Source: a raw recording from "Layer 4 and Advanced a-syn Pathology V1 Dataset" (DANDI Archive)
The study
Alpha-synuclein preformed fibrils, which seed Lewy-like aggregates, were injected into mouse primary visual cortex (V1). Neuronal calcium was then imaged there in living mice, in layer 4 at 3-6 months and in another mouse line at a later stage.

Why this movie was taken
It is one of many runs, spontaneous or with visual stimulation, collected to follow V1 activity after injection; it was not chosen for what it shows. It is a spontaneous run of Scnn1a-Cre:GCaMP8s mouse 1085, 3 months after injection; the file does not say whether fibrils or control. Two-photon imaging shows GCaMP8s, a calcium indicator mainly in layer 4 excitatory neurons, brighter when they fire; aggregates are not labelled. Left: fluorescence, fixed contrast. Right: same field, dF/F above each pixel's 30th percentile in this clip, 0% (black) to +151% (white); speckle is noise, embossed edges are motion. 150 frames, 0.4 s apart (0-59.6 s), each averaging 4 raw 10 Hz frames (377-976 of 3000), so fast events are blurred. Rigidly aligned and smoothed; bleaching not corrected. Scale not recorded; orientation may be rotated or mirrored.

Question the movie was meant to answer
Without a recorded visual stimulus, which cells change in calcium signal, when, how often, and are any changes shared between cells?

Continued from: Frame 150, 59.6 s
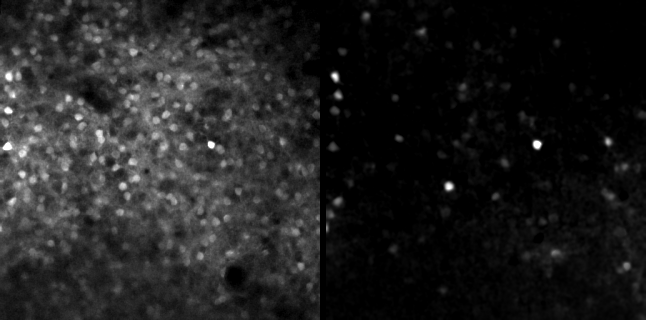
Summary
Layer 4 excitatory neurons of V1 normally receive thalamic and recurrent cortical input. Without a recorded stimulus, ongoing input and behavioural state can still make them spike, and the resulting calcium entry brightens GCaMP8s. Here firing was sparse and kept changing hands: a median of about three cells at a time, and never more than eleven, stood 60% above their surroundings. None of the brightest cells at 0.0 s was among the brightest at 59.6 s.

Activity passed through loose local episodes: near the strongly labelled edge (7.6-16.8 s), near the oval vessel (13.2-18.0 s and 27.6-36.4 s), and at the edge again (46.4-49.6 s), led by the same two edge neurons. Recruitment across much of the field followed at 54.8-56.8 s. Lulls came near 19.2, 39.2 and 45.6 s. Cells stopped separately and many stayed high for seconds, which suggests continued firing. Neuropil brightened briefly at 12.0, 20.0, 25.6, 35.6 and 44.4 s, and for about two seconds from 49.6 s, while few somata responded. Shared input is possible, but movement or focus change probably contributed, most clearly at 20.0 s.

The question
The movie largely answers this. Different neurons dominate at 0.0, 20.0, 36.4 and 59.6 s. Of 96 clearly changing cell-sized spots, 52 rose more than 60% above local neuropil: 33 once and 19 two to five times, for about 4 s each. The cell brightest at 0.0 s fired strongly again at 50.4 s. These counts are approximate, because fast spikes are blurred and the percentile baseline hides steady firing.

Some changes are shared. Small sets of separated cells jump in the same frame at 14.8, 16.0, 28.0, 41.2 and 46.8 s. Such coincidences exceed those in randomly time-shifted traces, even when neuropil flashes are left out, although coordinated focus changes could inflate this. Most of these cells then decay apart. Unknown treatment prevents any conclusion about fibrils.

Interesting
First, three distant neurons jump together at 28.0 s with little neuropil change, and two edge neurons start together at both 8.0 and 46.8 s. Common input or mutual connections could explain this. Confidence is high for the joint onsets, low for the cause. Longer recordings could show whether the same pairs keep recurring.

Second, neuropil brightens field-wide while most somata stay dark, most convincingly at 44.4 and 49.6 s, when the tissue barely shifts sideways. In layer 2/3 of mouse V1, neuropil fluctuations are coherent over at least 200 µm and only weakly followed by cells (PMC5519560), so mostly subthreshold, state-linked input is plausible. Axial shifts of several microns can also change fluorescence (PMC7318612). Confidence is low to moderate. Recording pupil and running, with a static second fluorophore, would test it.

Third, single neurons stay raised for many seconds, such as the cell on the round vessel's side from 20.0 s to about 28 s. GCaMP8s halves in about 0.2 s in mouse brain (PMC10060165), whereas calcium here commonly takes one to four seconds to halve, so firing probably tapers rather than stops. Confidence is moderate to high for sustained calcium, low for the mechanism. Targeted patch recording could separate spiking from slow clearance.

Fourth, a branching process beside an active soma brightens from 55.2 s and is mostly gone by 59.2 s while the soma stays bright. Faster dendritic clearance or waning input could explain this; focus drift or an overlapping cell could too. Confidence is low. Fast volumetric imaging of sparsely labelled cells would test it.

